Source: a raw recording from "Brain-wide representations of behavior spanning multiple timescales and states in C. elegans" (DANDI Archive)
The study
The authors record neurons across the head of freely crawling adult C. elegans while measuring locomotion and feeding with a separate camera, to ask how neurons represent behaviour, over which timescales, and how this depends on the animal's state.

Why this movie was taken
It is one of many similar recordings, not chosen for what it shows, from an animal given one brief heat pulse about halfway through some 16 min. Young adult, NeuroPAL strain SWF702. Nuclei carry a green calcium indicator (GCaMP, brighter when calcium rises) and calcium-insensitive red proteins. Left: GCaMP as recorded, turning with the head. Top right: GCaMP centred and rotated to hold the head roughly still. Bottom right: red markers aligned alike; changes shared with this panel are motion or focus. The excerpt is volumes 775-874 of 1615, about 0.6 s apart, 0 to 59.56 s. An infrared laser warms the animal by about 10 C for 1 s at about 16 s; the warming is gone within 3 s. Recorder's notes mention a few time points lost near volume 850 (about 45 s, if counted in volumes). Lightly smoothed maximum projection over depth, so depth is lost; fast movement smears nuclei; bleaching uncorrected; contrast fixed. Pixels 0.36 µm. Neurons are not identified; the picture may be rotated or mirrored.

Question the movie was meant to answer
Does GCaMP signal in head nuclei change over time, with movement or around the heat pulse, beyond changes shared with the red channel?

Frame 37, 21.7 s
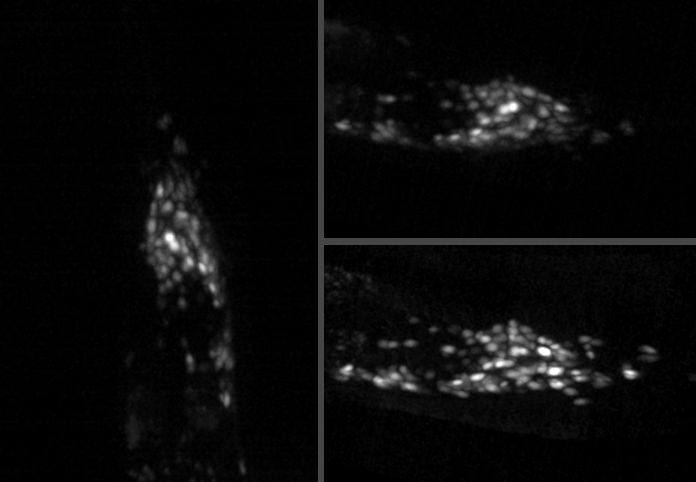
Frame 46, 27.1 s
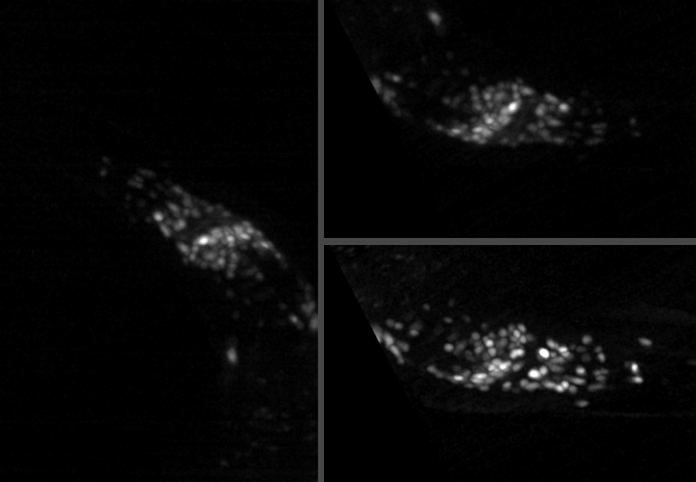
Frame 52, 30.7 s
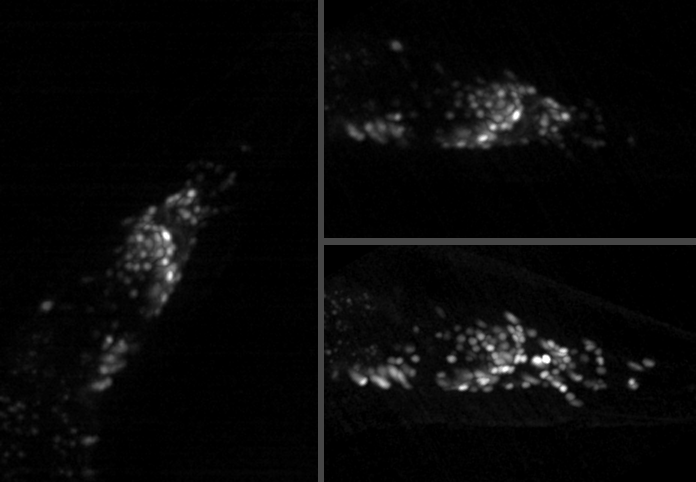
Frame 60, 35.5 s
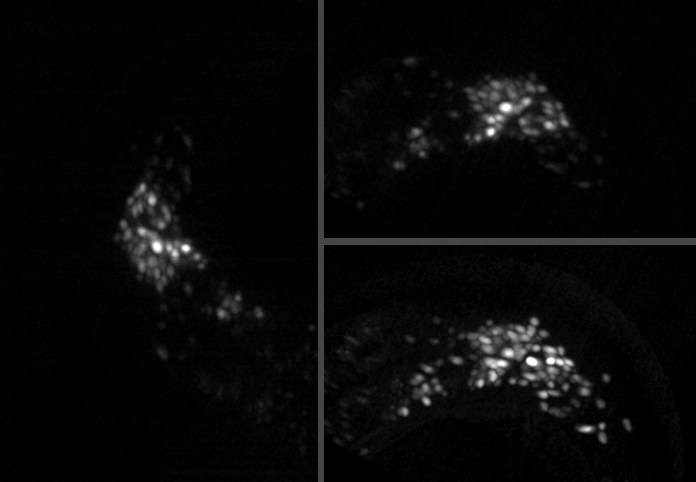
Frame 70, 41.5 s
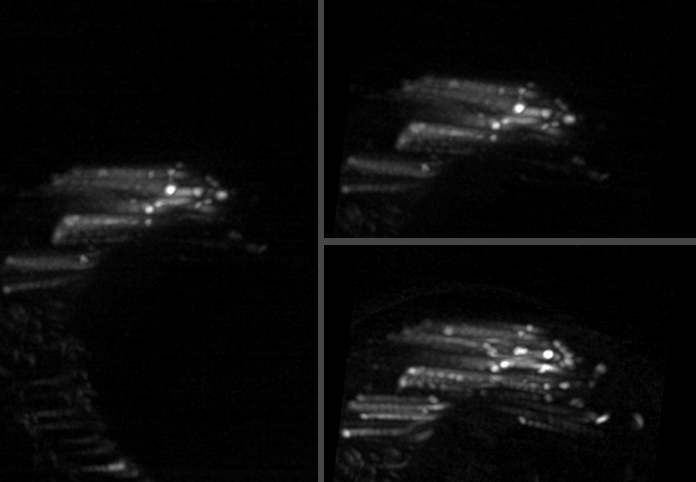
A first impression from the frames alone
A single large calcium transient in a dorsal neck cell, about 8 s after heat and just before a reversal. Seen: this cell's GCaMP is faint until it jumps at 24.1 to 24.7 s, to about seven times its pre-pulse level in the notes' measurement. It then decays smoothly over about 10 s while red stays near background. It moves with the tissue through a dorsal, a straight and a ventral posture. It stayed faint through an earlier dorsal bend and during the reversals before the pulse and after 50 s. Inference: this is a real calcium event, the largest single-cell change in the clip. Its link to heat, to the end of the forward bout or to the coming reversal is open, because it fired once. A similar cell fired in one other heated worm but not visibly in two.

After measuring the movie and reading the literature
Gut-then-neck-cell calcium sequence, probably a defecation cycle
A lone cell in the worm's neck that flashes after a heat pulse is probably not a neuron but the head mesodermal cell, firing a few seconds after what looks like the front of the gut lights up, the order known from each defecation cycle.

The flash is real: one event in this movie. A faint, isolated cell on the dorsal side of the neck, visible from the start, rises from 31 to 299 to 480 units between 23.5 and 24.7 s and is back at its pre-pulse level by about 36 s. It is unsaturated, and its small red change follows green as bleed-through would. The decay is bumpy. The picture is a projection over depth with fixed contrast; that could cause the bumps and distort lengths, but hardly a tenfold green-only rise in a cell already in view, seen again in a second worm. The 60 s excerpt, however, prevents any test of rhythm.

What cannot be tested comes first: no NeuroPAL identity, no depth planes, no view of the tail, no long trace. Identity below is therefore inference, which I hold at about 80%.

The cell is probably not a neuron. It has little of the red marker that fills the neurons around it and shows a tail running backwards. In a second heated worm, rec_16049379, the same-looking cell rises from about 90 to 806 and shows several branches. That resembles the head mesodermal cell, hmc, an H-shaped neck cell that spikes in the defecation cycle.

In 2 of 2 events, large diffuse bodies at the position of the front intestine brighten first. Here they rise from about 19.8 s, peak at 21.1 s and fade by 22.9 s; in the second worm they are bright at 19.8-21.1 s, onset out of view. The neck cell follows at 24.1 s and 22.3 s. The published order is intestinal calcium, then AVL with hmc, and neck contraction. The head also shortens by about 7% at 24.7-25.9 s, but only one valid frame precedes this, and an automatic measure shows similar dips elsewhere.

Several measurements count against this reading. Decay is faster than published (3.0-5.4 s against 9.55 s). No AVL spike was picked out. The other two heated worms show no neck-cell event in sampled frames, though a running rhythm predicts about one each. In one of these, gut-like bodies brighten without a neck-cell spike.

The reversal link is weak: the second worm fires near the end of a reversal. Published work ties backward movement to the defecation cycle.

The heat link is open. Two of four heated worms fired 6-8 s after the pulse, two did not, and unheated worms could not be traced. Other stimuli reset the clock, and blue light can induce a cycle. The window was chosen after the fact.

What is new is small: bright events in this pan-neuronal dataset may come from non-neuronal cells and may report defecation. The source paper could not be opened.

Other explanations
1. Dorsal neck neuron (RID, ALA or similar) responding to heat or behaviour: about 8%. For: timing after heat. Against: little red, branched or tailed signal, position behind the ganglia, gut-like flash first (2 of 2). 2. Another non-neuronal neck cell driven by the same event: about 10%. For: no red, and shape clear in only one worm. Against: hmc fits position, shape and large spike. 3. Focus, movement or projection artefact: about 2%. Against: visible beforehand, red not shared, seen in a second worm. 4. Reversal-linked signal: weak. In rec_16049379 it fires 1.8 s before the END of a reversal; here it stayed faint through a reversal of 14.5 s. Timing: ordinary cycle phase about 80%, heat-induced or heat-reset about 20% (2 of 4 fired 6-8 s after the pulse, 2 of 4 did not; no usable unheated control).

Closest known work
PMC10349088 (opened), the nearest: hmc calcium spikes every 50 s after the intestinal oscillation, in phase with AVL, causing neck contraction. Same: location, shape, gut-then-hmc order, single large spike. Differs: GCaMP there was targeted to gut, AVL and hmc, no heat pulse, slower decay. PMC4657007 (opened): defecation coupled to locomotion, backward movement peaking between the two body contractions; touch or vibration resets the clock, blue light induces a cycle or delays it by one period. Differs: not heat, no hmc imaging, stimuli given to L4 larvae. PMC9120479 (abstract only): AVL and DVB fire after the intestinal pacemaker. PMC13277833 (opened): repeated ASH activation lowers feeding and defecation; passages read report no acute induced cycle. Left as new: only that this signal appears unlabelled in a pan-neuronal recording, in 2 of 4 heated worms a few seconds after a heat pulse.

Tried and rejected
Automatic head compactness: spread falls from 47 to 42-46 at 24.7-26.5 s here, and to 43 at 23.5 s in rec_16049379, but equal or larger dips occur elsewhere in this clip (about 40 around frames 7-13), so it does not prove neck contraction. Automatic gut brightness was contaminated by cord neurons; hand seeds used instead, so absence of gut flashes was checked only in sampled frames. By-eye search for a co-firing AVL gave nothing clear, which is not evidence of absence. A green-only detector found both known events (558 and 893, lasting many frames); in the two other heated worms its maxima were 269 and 211 in isolated frames (rec_16049377, frames 25 and 78) and 127-186 in frames 92-97 (rec_16049371). These were not each inspected; the traced cell itself stayed faint in frame 92 of the latter.

